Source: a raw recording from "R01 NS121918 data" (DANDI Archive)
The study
The collection holds raw calcium imaging of the hippocampus (dorsal CA1) in freely moving mice exploring a maze, in sessions labelled before or after a manipulation. Neither the manipulation nor the research question is stated, and no position or behaviour data come with the movies.

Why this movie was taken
It is one session of many, labelled "pre manipulation", from an adult male mouse (subject 828, P172D), filmed with a head-mounted one-photon miniscope. GCaMP6s brightens as calcium rises in active cells. Left: fluorescence, with a dark rim at the edge of the optical field. Right: the same field as local dF/F against each pixel's median in the clip, diffuse background subtracted, lightly smoothed, from -0.4% (black) to +7.0% (white). Brain motion can also outline vessels there, and faint concentric rings are an artefact. The clip is an excerpt (raw frames 14037-15536 of 47479), 5 raw frames averaged into each of 300 frames, pixels binned 2x2: 0 to 59.8 s, about 0.2 s per frame if the stated 25 Hz is right. Motion and bleaching were not corrected. No scale or stimulus time is given; the view may be rotated or mirrored.

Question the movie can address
Where and when does local fluorescence change in this CA1 field during about a minute of the maze session, and which changes look like cell activity rather than motion?

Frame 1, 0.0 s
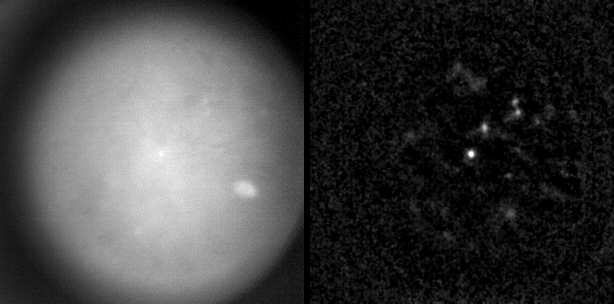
The field is dorsal CA1 of a mouse moving through a maze. Its principal cells are pyramidal neurons packed into a thin layer, with inhibitory interneurons among and around them. When a pyramidal neuron fires, especially in a burst, calcium enters through voltage-gated channels and GCaMP6s brightens, fading over about a second or more, so each flash is a slow, smoothed trace of spiking. In other work, many CA1 cells fire mainly at particular places, leaving most silent at any moment. With no position data, this clip can test when and where cells become active, but not what they encode.

Activity is sparse now. One cell near the centre is strongly active: it forms a compact, soma-like spot well above its own median and also stands out in the raw fluorescence. A neighbour and a close pair farther off are more weakly raised, probably other somata early or late in their transients; they could have fired before the clip began. The broader, dim patches may be out-of-focus cells or neuropil. The large bright oval in the raw view has no dF/F counterpart, so it is near its usual level: bright fluorescence here does not mean current activity, and its identity is uncertain.

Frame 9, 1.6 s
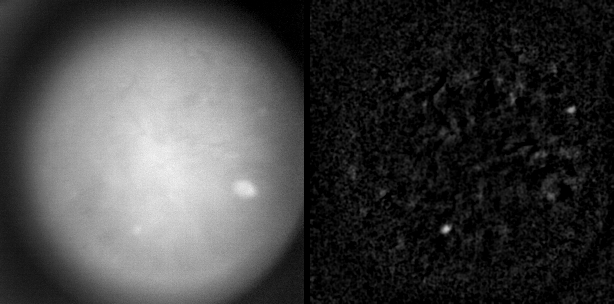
Activity passes between a few scattered cells rather than spreading through the tissue. The central cell falls from strong to weak within one frame and is gone by 0.6 s, while its neighbour outlasts it briefly. Another compact cell, farther from the rim-side oval, flares at 0.8 s and has largely faded by 1.0 s. A lower cell, weakly raised at 0.2 s, is strongest now and visible in the raw fluorescence, while one near the field's edge has brightened since about 1.0 s. Both probably fired recently, the lower one perhaps more than once.

These declines are quicker than my earlier second-long decay estimate and than GCaMP6s usually allows. Focus shifts or incorrect timing could contribute, though a field-wide focus change alone would not explain the central cell dimming while its neighbour persisted.

From 0.8 s, paired light and dark streaks trace vessel-like edges. The brain has probably shifted slightly, so they are not evidence of firing, and faint spots beside them are uncertain.

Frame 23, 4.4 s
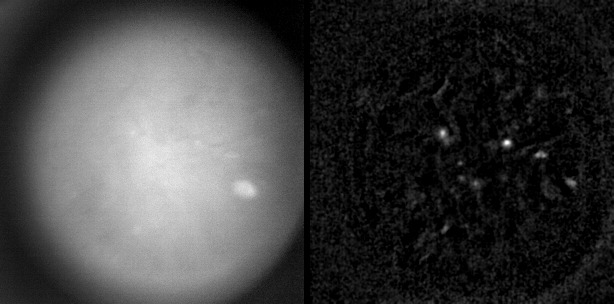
A handful of CA1 cells become active almost together at the end of this interval. An upper cell peaks alone at 2.2 s and two others rise at 2.8 s, then the field is nearly quiet at 4.0 s. One cell is already rising at 4.2 s, and by 4.4 s two are strongly raised, as is a more moderate structure toward the oval, all three visible in raw fluorescence, with weaker spots near the centre. They are scattered, so this looks like separate neurons firing within a few tenths of a second rather than a spreading wave. Shared input or chance overlap could both explain it, and a network burst remains a guess.

The lower cell stays raised to 2.0 s, falls to its usual level by 2.4 s, is strongly raised again at 3.0 to 3.2 s and nearly gone by 4.0 s. The tissue shifts sideways by much less than the width of a soma, and the dip remains once that shift is allowed for, so a second burst is the likeliest cause and repeated firing by this cell gains support.

The vessel streaks come and go as the brain moves. They return at 4.4 s, but the strongest spots are compact and lack an equally strong dark partner, so activity is likelier there.

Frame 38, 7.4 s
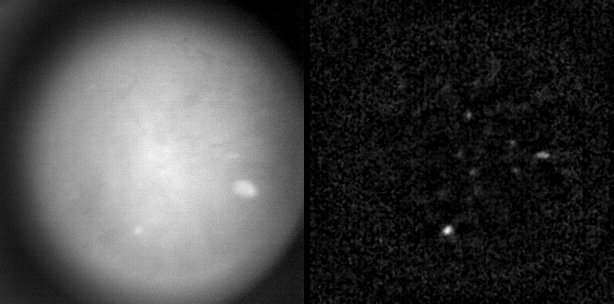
The lower cell becomes active again after a second small group has flashed and gone. The two strong cells of 4.4 s fade separately: one is nearly gone by 4.8 s, the other by 5.0 s. At 5.4 to 5.6 s two neighbouring cells toward the oval brighten, one to about 5% above its median, while the field-edge cell is also raised, and the pair is lost by 6.0 s. Activity is therefore brief and individually timed, with no sustained network event.

Apart from a faint trace at 5.4 s, the lower cell is at or below its median until 6.6 s. It then rises at 6.8 s, sinks by 7.2 s and is stronger still at 7.4 s, visible in the raw fluorescence. It stays compact and in place with vessel streaks (6.8 s) and almost without them (7.4 s), so two closely spaced bursts are likelier than motion. This supports repeated firing by this cell; whether the mouse re-entered a preferred place cannot be tested.

The elongated structure toward the oval is raised at 5.4 to 5.8 s and again from 6.4 s; calcium or focus could explain it. The spot flanking the oval follows its margin, so motion is likelier there. A weaker, compact cell appears above centre at 7.4 s.

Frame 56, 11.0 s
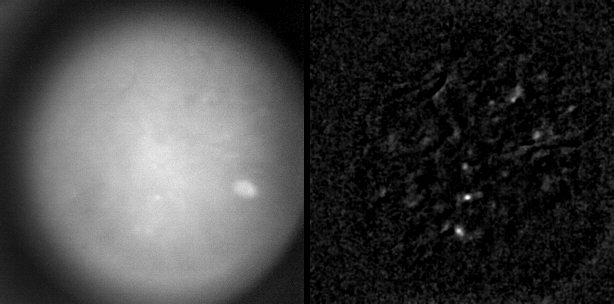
Activity keeps moving among scattered CA1 cells, while the lower cell fires again and again. Two central cells brighten at 7.6 to 8.0 s as the lower one falls silent. The lower cell returns at 8.6 s, reaches one of its highest levels at 8.8 to 9.0 s, sinks by 9.2 s, is raised once more at 9.6 s and is lost by 10.4 s. Separate bursts are the likely cause. The elongated structure toward the oval is at or below its median through the 8.8 s peak, so a shared focus change explains that rise poorly.

Two compact cells below centre are strongly raised at 9.2 s and gone by 9.8 s. An upper cell flares at 9.6 s, stronger than either, and has largely faded one frame later. Another, nearer the oval side, builds from 9.8 s, peaks at 10.4 to 10.6 s, when it stands out in the raw fluorescence, and is mostly faded by 11.0 s.

At 11.0 s a spot almost matches the lower of the 9.2 s pair, so that cell may have fired again, or a close neighbour did. Strong vessel streaks show the brain has shifted. The bright low spot at 11.0 s is clearly displaced from the repeatedly active cell, so it is probably a neighbour.

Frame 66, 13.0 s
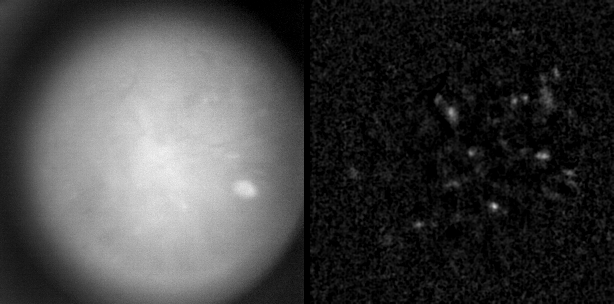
Three scattered CA1 cells peak together and fade in parallel, then the active set turns over almost completely. The below-centre cell, its lower neighbour and a cell toward the oval all peak at 11.2 s, 5 to 7% above their medians. The first two then decline smoothly over about 0.8 s and are lost by 12.0 s, as calcium clearing after a burst would; the cell toward the oval has nearly gone by 11.8 s. Their shared timing suggests common input, though chance overlap is possible. Vessel streaks show the brain is displaced, but the displacement hardly changes as the cells dim, so sideways motion does not explain their loss.

As the streaks weaken, two adjacent spots appear lower down by 12.0 s. One stays raised for more than a second and strengthens by 13.0 s while its partner fades, best explained by two neurons with separate calcium histories. At 12.8 s the central cell that dominated the opening of the clip flares again in the same place and is halved by 13.0 s, so it has probably fired a second burst.

Several other spots, including the elongated structure toward the oval, emerge between 12.6 and 13.0 s. Shared input could recruit them, but a focus change could reveal them together. The larger upper patch beside a dark vessel edge is especially uncertain.

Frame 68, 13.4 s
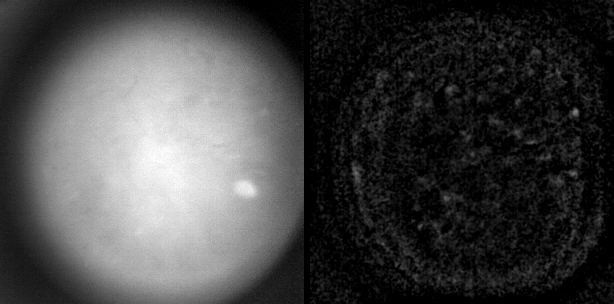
The scattered CA1 signals disappear almost together, an unusually abrupt collective loss. At 13.2 s the lower cell has dimmed, its neighbour toward the field edge and the elongated structure toward the oval persist, and several weak spots appear around the upper pair, about a dozen in all. One frame later they have lost some two thirds of their summed brightness. Single cells have faded this quickly before, but so many fading at once needs a shared cause. It could be the end of a brief common burst, or the tissue moving along the optical axis.

The raw view brightens by about 6% across the field in the same step, while the oval and vessels hardly shift sideways. The vessels keep their contrast, which gives no sign of a large change of focus, though somata at another depth could still be affected. Diffuse calcium in neuropil or out-of-focus cells could add such a glow, but would not by itself erase sharp somata. Focus and shared activity therefore both remain open for the group that emerged by 13.0 s.

A compact spot near the field's edge, seen at 13.2 s, persists at 13.4 s when most others are lost. It may be an active cell.

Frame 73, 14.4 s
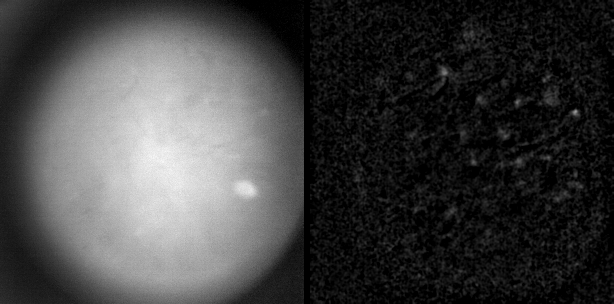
The clearest candidate for firing is the cell near the field's edge. It is weak through 13.8 s, rises by 14.0 s, is strong at 14.2 s and remains raised at 14.4 s in the same place. That favours calcium entry during a burst over a newly focused cell, though focus may shape its size. A second compact cell, toward the upper field, also peaks at 14.2 s, where both show in the raw view, but it has mostly faded one frame later.

The elongated structure near the oval returns at 13.6 s, peaks across 13.8 to 14.0 s and has halved by 14.2 s. Its rise could be calcium in an obliquely seen cell or process, and its fall is as brisk as that of other cells here. It falls while the broad raw glow is still high; the glow drops only at 14.4 s. The two are therefore not locked together, which weakens the case that one change of focus produced both.

By 14.4 s vessel streaks reappear, showing a small sideways shift, so the new spot at the upper vessel edge is poor evidence of firing.

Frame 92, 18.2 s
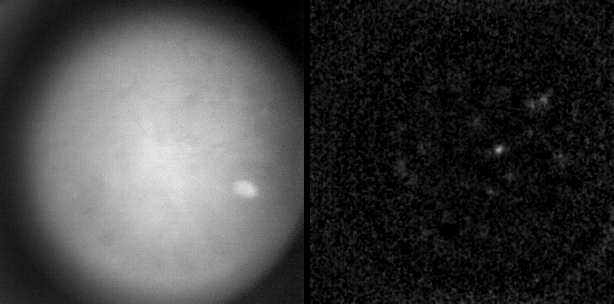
CA1 activity again passes among a few scattered neurons, and two of them stay active for a second or more. At 15.0 s one cell near the centre, toward the oval, is strongly raised, with compact neighbours below it. One frame later a close neighbour and another cell nearby flare to about 6%, and the lower cell follows at 15.4 s. These strong signals are brief, each largely gone within 0.4 to 0.6 s.

An upper cell behaves differently: it rises by 15.6 s and stays raised in place, waxing and waning, until 16.8 s. Lasting or repeated firing best explains this. A different trio brightens from 17.4 s and is nearly gone by 18.0 s.

The central cell of 15.0 s meanwhile recovers in the same place, flickers at 17.4 s and then builds steadily from 17.8 to 18.2 s. Its first appearance lay beside a vessel streak, but this one comes almost without streaks, and a gradual build in place suits calcium accumulating during a renewed burst.

The field-edge cell, weak at 15.0 s, brightens again at 15.2 s and is lost by 15.6 s, so it has probably fired again since 14.2 s.

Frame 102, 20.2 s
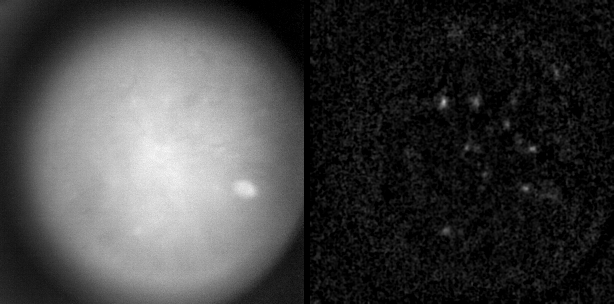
CA1 activity keeps changing hands among nearby neurons. The recurring central cell goes on building in place to a peak at 18.4 to 18.6 s, dims at 18.8 s and is lost by 19.2 s. A slow climb followed by a quicker fall, with few vessel streaks, supports a renewed burst.

An upper cell flares at 19.0 s and lingers faintly in place to 19.4 s while the streaks change, as decaying calcium should. The brightest signal, at 19.6 s, is drawn out along a vessel, with dark edges beside it. Beneath the streak is a compact core, about 7% above its median and visible in the raw fluorescence, that fades in place at 19.8 and 20.0 s as the streaks weaken. A cell lying on the vessel probably fired, and brain movement stretched its outline.

Lower down, one cell is weakly raised at 19.2 s, a clearly separate neighbour flares at 19.8 s, and a dim spot returns near the first at 20.2 s. The oval barely moves sideways, so these are probably two cells. At 20.2 s two upper cells and several weaker spots are raised together, which shared input or a focus change could explain.

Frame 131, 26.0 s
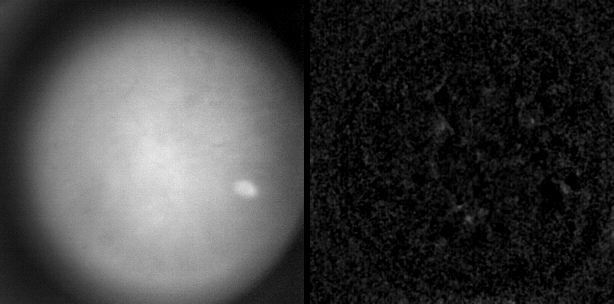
CA1 reaches a brief, widespread peak, then returns to a few cells at a time. The lower cell and a cell toward the upper field are already strong at 20.6 to 20.8 s, and by 21.2 s about ten compact or paired spots lie between the upper cells and the oval. Shared excitatory input could recruit them, perhaps in a population burst, but they are not all simultaneous: several peak in turn between 20.6 and 21.4 s, and no wavefront is evident.

The strongest spot at 21.2 s lies where an upper cell stayed active around 16 s, so that cell has probably fired again. The upper cell of 20.2 s, or one very close, is raised at 22.2 s, when most others are lost.

The field is nearly silent around 23.0 s. Single cells then flare in turn: an upper one at 23.6 s, one nearer the centre at 24.4 s, the lower cell at 24.8 s, and a sharp, soma-like central cell at 25.6 s, visible in the raw fluorescence. Each rises within a frame or two and is gone in about half a second. The field-edge cell stays faintly raised from 23.2 to 24.0 s.

Vessel streaks and a dark-bright pair at the oval show renewed brain movement by 26.0 s, but a faint low spot keeps its place from 25.8 s, so it is probably a cell.

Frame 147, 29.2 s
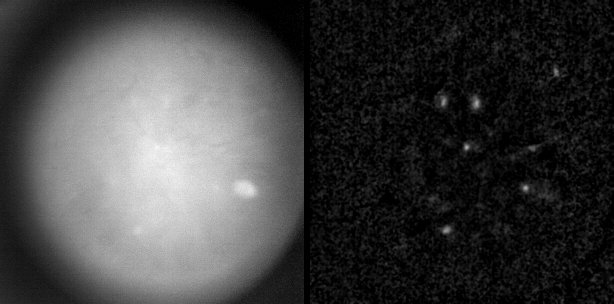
CA1 firing stays sparse while the brain moves, then several separate neurons are raised together. At 26.6 s the central cell of 25.6 s forms a sharp spot again in exactly the same place, visible in the raw fluorescence, and is lost by 27.0 s. Two similar pulses a second apart suggest two bursts. An upper cell stays raised in place from 26.4 to 27.6 s, right through the strongest vessel streaks, so movement here does not erase calcium signals wholesale.

A spot beside a vessel streak at 27.6 s lies where the recurring central cell was active around 18.6 s. It strengthens in place at 27.8 s as the streaks weaken, so renewed firing is more likely than an edge effect. At 28.0 s a cell toward the upper field flares to more than 7%, the strongest signal of this interval, and halves roughly every frame until it is nearly lost by 28.6 s, while a second cell peaks at 28.2 s.

An upper cell is then strong at 28.8 and 29.0 s. By 29.2 s at least five scattered somata are raised, including the lower cell and a close neighbour of that upper cell, with few streaks and no dark-bright pair at the oval. Shared input or chance overlap could explain them.

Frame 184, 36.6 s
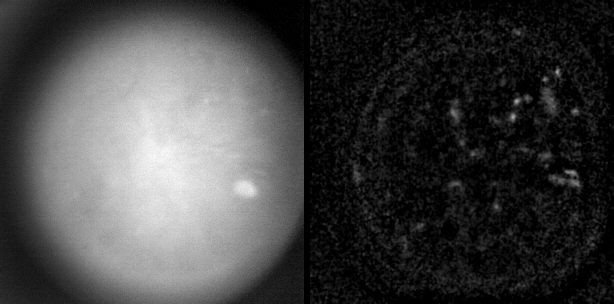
CA1 passes through several short, separate bouts of firing and ends with the most crowded field so far. After 29.2 s new cells flare in turn: a low one and a cell toward the upper field at 30.0 s, a central one at 30.2 s, while a cell at the far edge, away from the oval, fades slowly until 31.0 s. The field-edge cell near the oval side is weakly raised around 31.4 s, back at its usual level by 32.2 s and strong at 32.6 s, decaying over the next half second. Two pulses in place fit separate bursts.

Lower down, one cell stays raised in place from 33.4 to 34.2 s, and a neighbour flares as it fades, from 34.2 to 34.8 s. Both last long enough to suit GCaMP6s.

The compact upper cell at 35.4 s, clear in the raw view, lies where cells were raised at 9.6 and 29.2 s, so it has probably fired before. Another upper cell climbs to a peak at 35.8 s, when the elongated structure toward the oval is also bright.

By 36.6 s some fifteen spots are raised, many toward the upper field edge. Shared input could do this, but the streaks beside the oval strengthen too, so axial movement may reveal some of the group. The broad upper patch is especially weak evidence of firing.

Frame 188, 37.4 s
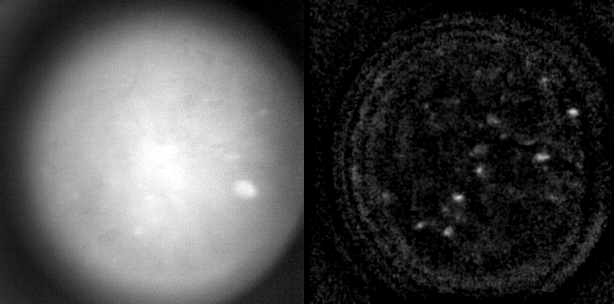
The active set shifts from the upper field to the centre and below. A compact cell near the rim, above the oval, the field-edge cell of earlier bouts, is weak at 36.6 s, then climbs and holds from 37.0 to 37.4 s in the same place, visible in the raw fluorescence. That lasting rise suits a burst reported by GCaMP6s. A central cell rises at 37.2 s and persists where one was active at 25.6 and 26.6 s, which argues for a renewed burst in a known cell.

The lower of two upper cells flares sharply at 36.8 s and falls by about half with each frame, to nearly nothing by 37.2 s. That is brisk for GCaMP6s but typical of the cells in this record. The broad upper patches and the streaks beside the oval subside over the same period, so some change of focal plane is possible, but the vessels do not blur.

At 37.4 s three compact somata stand out lower down, the repeatedly active lower cell among them, as the raw field brightens by about 7%. The dark surround outside the optical field brightens too, so general light contributes and the glow is not all calcium. Shared input could recruit the trio, though chance is possible. Their persistence will be the better test.

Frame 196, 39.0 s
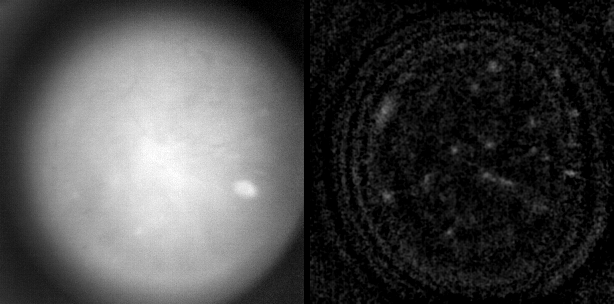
CA1 activity thins while a few cells take turns. The lower trio partly passes the persistence test: each fades in place over 0.4 to 0.6 s, as calcium should after a burst, and the lowest returns weakly in the same place at 39.0 s, so it has probably fired again.

Two cells follow at 37.6 to 37.8 s, one upper and one central, and both have largely faded by 38.2 s. The rim cell falls to its usual level by 37.8 s and recovers in place at 38.4 to 38.6 s. Renewed firing is plausible, but this cell is bright even at rest, so small focus changes would show in it more readily than in cells that are dark between bursts. A cell at the far edge, away from the oval, is steadier, weakly raised from 38.2 to 39.0 s, which suits lingering calcium.

The strongest flash, at 38.4 s in a compact upper cell, lies exactly where one flared at 36.8 s and is still strong at 38.6 s. Two such flashes 1.6 s apart, with silence between, suggest repeated bursts. Another cell, nearer the centre, flares at 38.6 s and leaves a fading trace at 38.8 s.

The broad patch near the edge opposite the oval is larger than the soma-like spots, and the line below centre at 39.0 s could be a vessel edge or a process; neither clearly shows firing.

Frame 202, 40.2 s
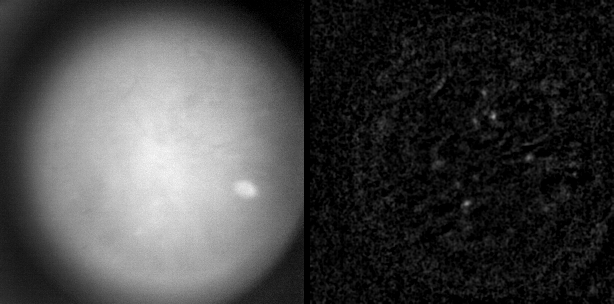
CA1 activity shifts from the edge and lower field toward the centre, with one of an adjacent pair of upper cells giving the clearest new calcium signal. That cell is absent at 39.6 s, strong at 39.8 s and fades in place through 40.2 s. Its neighbour rises from faint to strong by 39.8 s but is nearly lost one frame later. They share a small area, so a focus change alone explains their divergence poorly; separate bursts are likelier, though shared input could have started both.

The cell at the far edge, away from the oval, stays raised to 39.6 s, supporting lingering calcium. The lowest cell peaks at 39.2 s and persists unevenly to 40.0 s. A nearby cell is absent at 39.8 s and appears abruptly at 40.2 s, the fast onset expected when calcium enters during a burst.

A central cell is weakly raised at 39.4 s, fainter and smeared at 39.6 s as vessel streaks appear, and clearly stronger at 39.8 s. Movement may have blurred one transient, or the cell fired twice. The line at 39.0 s shrinks to a compact spot at 39.2 s, so it may have included a cell.

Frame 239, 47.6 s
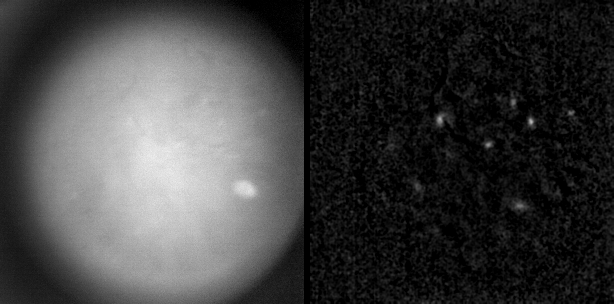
One low CA1 neuron gives a long, repeated calcium signal, while others come and go around it. It is raised in the same place almost continuously from 43.0 to 45.4 s, with peaks at 43.6 to 44.2 s and again at 45.2 s, and is near its median by 46.4 s. It stands out in the raw fluorescence and stays visible through the largest sideways brain shift so far, at 43.0 s. A prolonged series of bursts fits best.

The 40.2 s set has gone by 41.2 s, when a central cell flares to almost 9%, followed by an upper cell at 41.4 s. Both fade over the next few frames, and at 41.8 to 42.0 s three more are strong, two of them close neighbours. At 46.0 s three central cells stand out together, one falling by more than half in a single frame.

The field-edge cell peaks at 45.6 to 45.8 s, returns to its usual level by 46.8 s and is raised again from 47.2 s. An upper cell switches on at 46.4 s and stays raised in place through 47.6 s. Lasting firing is the likeliest cause, since its neighbours turn over around it. A spot at the end of a vessel streak appears at 47.6 s where an upper cell has been active before, so it is probably a cell rather than an edge.

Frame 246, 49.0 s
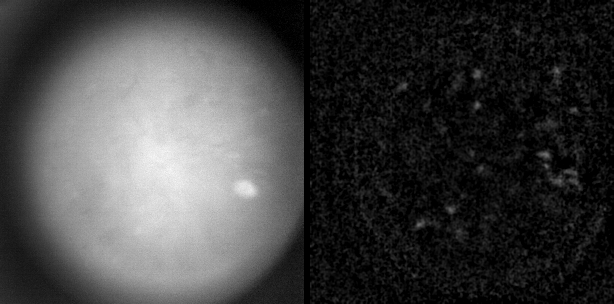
CA1 passes from a few overlapping transients, through near-silence, to another scattered set. The upper cell that switched on at 46.4 s stays clearly raised in place through 48.0 s and fades gradually, still faint at 48.4 s. Two seconds of signal in one place, while others change around it, makes it the clip's most sustained transient so far and strong evidence of lasting or repeated firing.

The field-edge cell brightens to 48.0 s. The central cell dims as neighbours appear beside it, and another compact cell flares at 48.0 s amid vessel streaks, halves by 48.2 s and is almost gone by 48.4 s. The cells fade over several frames rather than at once, so the near-silence at 48.6 s needs no shared change of focus; several transients simply run out together. The field-edge cell is faint again at 48.6 s and after.

The broad spot nearer the oval holds from 47.6 to 48.4 s and then fades, as a slightly out-of-focus cell would. The spot at the streak's end more than halves by 47.8 s but keeps its place, which suits a brief transient as well as motion.

At 49.0 s several weak, compact spots appear in the upper and lower field; new firing or refocusing could explain them. The irregular patches around the oval's margin are more likely motion.

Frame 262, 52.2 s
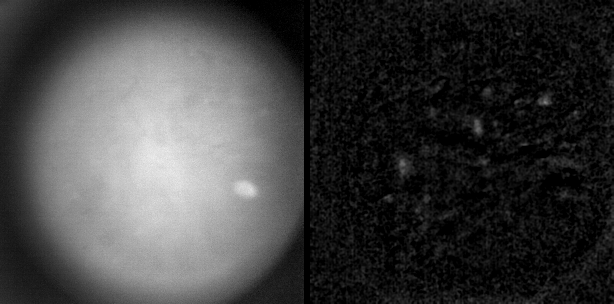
One low CA1 neuron stays intermittently active through a stretch in which most others change over. It is the cell seen firing repeatedly before, raised in place from 50.2 to 51.6 s with small peaks near 50.4, 50.8 and 51.4 s, and silent by 51.8 s. A cell at the far edge, on the side away from the oval, is weakly raised from 50.0 to 51.8 s. Both remain when the rest of the field is nearly quiet at 51.6 s, which suits lasting or repeated firing.

The strongest signal is briefer: a compact upper cell rises at 49.4 s, peaks at 49.6 s, visible in the raw fluorescence, holds at 49.8 s and is weak in the same place at 50.0 s. A burst is likely. A second upper cell is raised from 50.2 to 50.8 s, and a cell below centre flares alone at 51.8 s.

A slanting row of weak spots at 50.0 s is gone by 50.6 s; neighbouring cells or a vessel edge could produce it. Most spots from 49.0 s do not last, weakening the case for firing there. At 52.2 s the far-edge cell has faded, and a broader patch appears at a different place on that side. It and the elongated spots accompany streaks and are uncertain.

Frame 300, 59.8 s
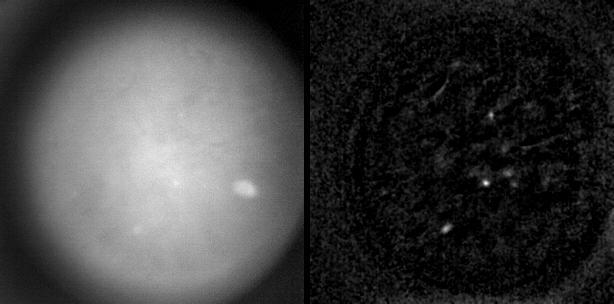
CA1 ends the clip with a run of strong transients, still in a few scattered neurons at a time. At 52.8 s two cells, one toward the upper field and one below centre, flare together in one frame and decay by about half with each frame, followed by a central cell at 53.0 to 53.2 s. A cell on the side away from the oval flares at 53.8 s, the lower cell firing beside it, and several more are raised at 54.6 s.

After a quiet moment, a cell below centre peaks at 55.2 s. Two closely spaced upper cells follow, one raised from 55.4 to 56.0 s and the other peaking at 56.0 s at more than 8%. The cell of 53.8 s returns in place at 56.2 s, and four further cells rise at 56.8 s. Most have largely faded within half a second, and turnover is nearly complete from one second to the next.

The recurring central cell is raised once more at 58.8 to 59.2 s, in the place where it fired around 15.0, 18.6 and 27.8 s. At 59.8 s a central and the lower cell stand out in the raw view, with a weaker upper one. Sharp vessel lines show a small sideways shift, but the central cell was already bright at 59.6 s in the same place, so firing is likely. Coordinated recruitment remains unproven.

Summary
Dorsal CA1 pyramidal neurons are mostly silent at any moment. When one fires a burst, calcium entry brightens its GCaMP6s, so the cell appears as a compact spot. Over this minute about five spots are raised at a time on average, and the active set turns over without a visible travelling wave. A central cell leads at 0.0 s and flares again at 12.8 s. One low cell fires repeatedly throughout, most strongly at 7.4, 8.8 and 43.0 to 45.4 s. The most crowded moments include 10.8 to 11.2, 13.2, 36.6 and 46.0 s, with near-silence at times between, as at 23.0 and 35.0 s. Strong single transients come at 28.0, 41.2, 52.8, 53.8 and 56.0 s.

Most transients are brief: they jump up within a frame or two and then halve in about 0.2 s at the stated frame rate, against mean half-decays of roughly 0.4 to 1.8 s for GCaMP6s in mouse cortex (PMC4177405). Two other mice in the collection show the same speed, and decays are just as brief while the tissue is still. Motion is therefore not the general cause. The stated timing may be compressed, or signals may truly be short.

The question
Largely yes. The changes are mainly compact, soma-like spots across the central, upper and lower field, some nearer its edge. Sideways movement stays below one displayed pixel, enough to draw the vessel streaks (from 0.8 s) and dark-bright oval edge (26.0 s), but too small to create or hide a soma. Typical spots rise faster than they fall, as calcium does, whereas dark motion edges rise and fall symmetrically. Activity is best supported in cells that are dark at rest and hold their place: the recurring central cell at 17.8 to 18.8 s, an upper cell from 46.4 to 48.4 s, and the strong flashes above. Cells bright at rest, such as the field-edge cell and the elongated structure, partly follow vessel contrast, so focus shapes them too. The low cell is also bright at rest, but its strong pulses occur independently of those structures. The joint loss at 13.4 s remains ambiguous. Absolute burst durations are unreliable.

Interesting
1. Some neurons are reused. The recurring central cell is raised near 15.0, 18.6, 27.8 and 59.2 s, a second upper cell at 36.8 and 38.4 s, and the low cell many times. This could reflect re-entry into a preferred place or a generally excitable cell. I am fairly sure they are the same cells, but not why. Cell traces aligned to tracked position would test it.

2. Scattered cells sometimes rise together, as at 4.4, 11.2 and 36.6 s. Shared input or a population burst could do this. Low confidence: for the stronger transients, overlap was no greater at its peak than when each cell's trace was shifted at random in time. Simultaneous local field recording over a longer stretch would test it.

3. Transients are faster than expected. A frame-rate error, dropped frames, or genuinely brief calcium could explain it. I am confident of the speed in frames, not in seconds. Checking the camera's time stamps would settle the timing.

4. The oval stays bright, varying by only about 1% over the minute. It could be an overexpressing or unhealthy cell, or autofluorescent material. I am fairly sure it shows no large transient, but not what it is. Calcium-insensitive excitation and later histology could tell.

